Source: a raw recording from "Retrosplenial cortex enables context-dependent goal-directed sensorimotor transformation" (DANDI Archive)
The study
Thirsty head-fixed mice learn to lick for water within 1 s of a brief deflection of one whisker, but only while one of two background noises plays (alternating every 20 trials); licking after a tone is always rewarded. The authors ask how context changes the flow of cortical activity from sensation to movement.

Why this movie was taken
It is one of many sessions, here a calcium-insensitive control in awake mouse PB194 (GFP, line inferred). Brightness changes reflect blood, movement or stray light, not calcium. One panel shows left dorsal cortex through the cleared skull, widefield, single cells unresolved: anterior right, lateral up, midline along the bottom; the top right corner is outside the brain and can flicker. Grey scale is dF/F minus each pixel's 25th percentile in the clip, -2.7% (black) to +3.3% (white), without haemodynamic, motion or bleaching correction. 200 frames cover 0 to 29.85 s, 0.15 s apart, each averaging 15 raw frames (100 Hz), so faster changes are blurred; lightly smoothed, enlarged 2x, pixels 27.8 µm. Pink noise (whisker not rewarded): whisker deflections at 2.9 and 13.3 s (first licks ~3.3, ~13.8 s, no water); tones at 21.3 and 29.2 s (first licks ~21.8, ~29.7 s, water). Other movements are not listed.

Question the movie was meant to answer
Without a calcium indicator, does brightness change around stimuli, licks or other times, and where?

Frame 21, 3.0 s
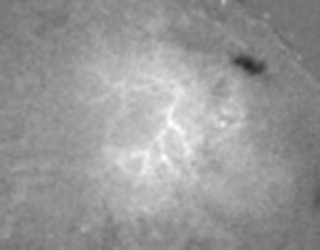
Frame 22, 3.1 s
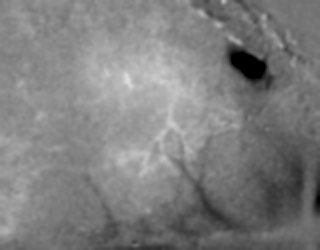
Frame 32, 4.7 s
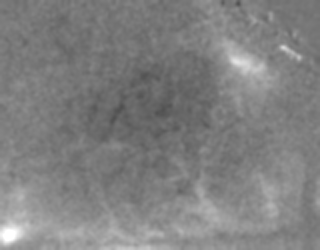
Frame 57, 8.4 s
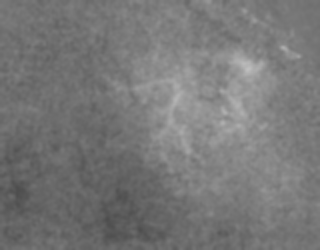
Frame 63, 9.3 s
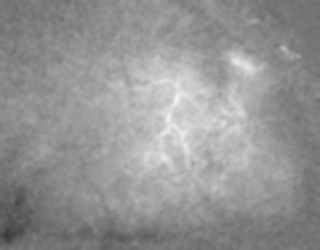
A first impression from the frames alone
All four stimuli arrive while the arterial tree is in its pale, probably constricted state. Seen: the tree is pale and its halo bright at both deflections (2.9 and 13.3 s) and both tones (21.3 and 29.2 s), and each pale state began before the stimulus. The dark states fall between trials. Inference: if trials start only after a quiet period, or if the mouse anticipates them, stimulus timing samples one vascular phase. Trial averages would then start from a high baseline and tend to fall afterwards, imitating delayed suppression. The tree is pale for a large share of the clip, so four of four could be chance.

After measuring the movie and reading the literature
Stimuli came while surface brain arteries looked pale
In this clip all four cues arrived when the brain's surface arteries looked pale, but in five other clips cues did not arrive in an unusually pale state; at most the task, which waits for licking to stop, may keep cues out of the darkest, blood-rich moments.

The test that matters most came out against the strong claim. Stimuli met an unusually pale vascular state in 1 of 6 clips, the one where it was noticed, and in 0 of the 5 others, including a second session of the same mouse. Over 12 onsets in the three other GFP clips, pre-trial brightness equals random times (0.53 against 0.54, p=0.54). Whole sessions and lick-matched times could not be tested.

In the main clip the observation itself is real. The mouse carries no calcium indicator, so brightness follows light absorbed by blood. Before 4 of 4 stimuli the central arterial tree is pale and had been above its median for more than a second. The centre lies at the 64th to 96th percentile. The weakest case is 13.3 s, where the halo was already fading. The pattern reverses sign on the same vessels and is not image displacement. Random times reach such values in 0.2 to 2% of draws, but that figure is post hoc. Narrowing is inferred; vessel width was not measured.

A narrower claim survives only as a possibility: stimuli avoid the dark phase. The Methods require a final 2-5 s without licks. Of 12 isolated movement bouts in four GFP clips, 10 were followed by darkening and then brightening from about 2.5 s; two were not darkened. None of 16 GFP onsets fell in the darkest quarter, against 2.9 expected (p=0.033). Without the main clip this is 0 of 12 (p=0.095), and over all six clips 2 of 23 (p=0.10). Licking as the cause is untested, because later licks and face movements are not listed. Quietness also fails to explain why the main clip's pre-stimulus seconds were paler than 93-100% of its other quiet windows. In PB193 they were below the quiet median.

The suggested falling artefact is not separated from licking. Bright windows away from trials fell in 4 of 4 GFP clips, as return toward the average predicts. GFP trials with a lick fell in 8 of 8 measurable cases; of five without a lick, two fell by more than 0.5%, one was flat and two rose. The authors subtract a 250 ms baseline per trial; its effect on averages was not tested.

Excerpting can produce this result: 30-s clips hold three or four onsets. Display offset and frame averaging cannot explain it.

The nearest paper opened, PMC12119086, already shows vessel-linked GFP brightness changes with behaviour. What remains is an untested hint about which vascular state a no-lick rule selects.

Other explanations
1. Chance and selection alone, no task relation: about 30%. For: 40% of frames qualify; other GFP clips p=0.54; dark avoidance p=0.095 without the main clip. Against: p=0.002-0.02 in the main clip, post hoc.
2. Anticipation in some sessions: about 10%. For: paler than other quiet windows here. Against: absent in this mouse's second session and in two other mice; halo already falling before 13.3 s.
3. Motion, drift or display artefact: about 5%. Against: checks.
Projection and excerpting: one wide-field panel, no projection. The per-pixel 25th-percentile offset is constant in time and cannot alter temporal ranking, but defines 'pale' only relative to this clip. Frame averaging was tested with a guard frame. Excerpting matters: each clip is 30 s, starts 2.9 s before a trial, and holds 3 or 4 onsets, so selection can produce 4 of 4.
Sub-claim that averages fall because they start high: possible, not separated. Bright windows fell by a median 1.39% in the main clip, stimulus windows included. Bright windows away from trials also fell, medians -2.78, -0.54, -0.87, -0.78% in 4 of 4 GFP clips (10, 14, 25, 30 overlapping windows). After GFP trials without a lick the change was mixed: catch -0.01, +0.31, +0.97%; whisker no-lick -0.55, -0.59%. GFP trials with a lick and enough later frames fell in 8 of 8, by 0.41 to 1.67%, so licking-related blood increase is an equal or larger cause.

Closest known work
Nearest: PMC12119086 (opened, passages): GFP brightness in widefield and two-photon mouse cortex changes with locomotion and stimuli and correlates with vessel dilation. Same signal; it differs in aligning to events and not asking which vascular phase trials start in. Left as new: only the possibility, not established here, that a no-lick start rule makes stimuli avoid the dark phase.
PMC13313688 (opened, passages and Methods): same data; gives the rule and baseline subtraction, not the vascular phase.
PMC9010417 (opened, passages): locomotion timing relative to whisker stimulation alters evoked haemodynamics and more locomotion prolongs the return to baseline; ranked by movement, not lick-gated.
PMC8802326 (opened, passages): review; fidgeting drives spontaneous haemodynamics and arterial dilation; no task gating in the passages read.
PMC9049970 (opened, passages): human task-locked haemodynamic responses, citing Sirotin and Das 2009 (not opened); closest to the anticipation rival, other species.
PMC7758068 (search abstract only): sleep raises blood volume and arteriole diameter.

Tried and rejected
Motion as source of the pale tree. Saturation or repeated frames. General pre-stimulus paleness: negative in 5 of 5 other clips. A simple rise of brightness with quiet time: the 0-1 s bin varies by mouse, and 1 of 12 clip-threshold combinations reverses between 1-2 and 3-4.5 s. My first account said no-lick trials did not fall; that used catch trials only, and two whisker no-lick trials did fall. Tree masks in other clips were automatic and include other vessels, so central brightness carries the weight there. Windows overlap, cut-offs were several and uncorrected, and the later tests were designed after seeing the data.

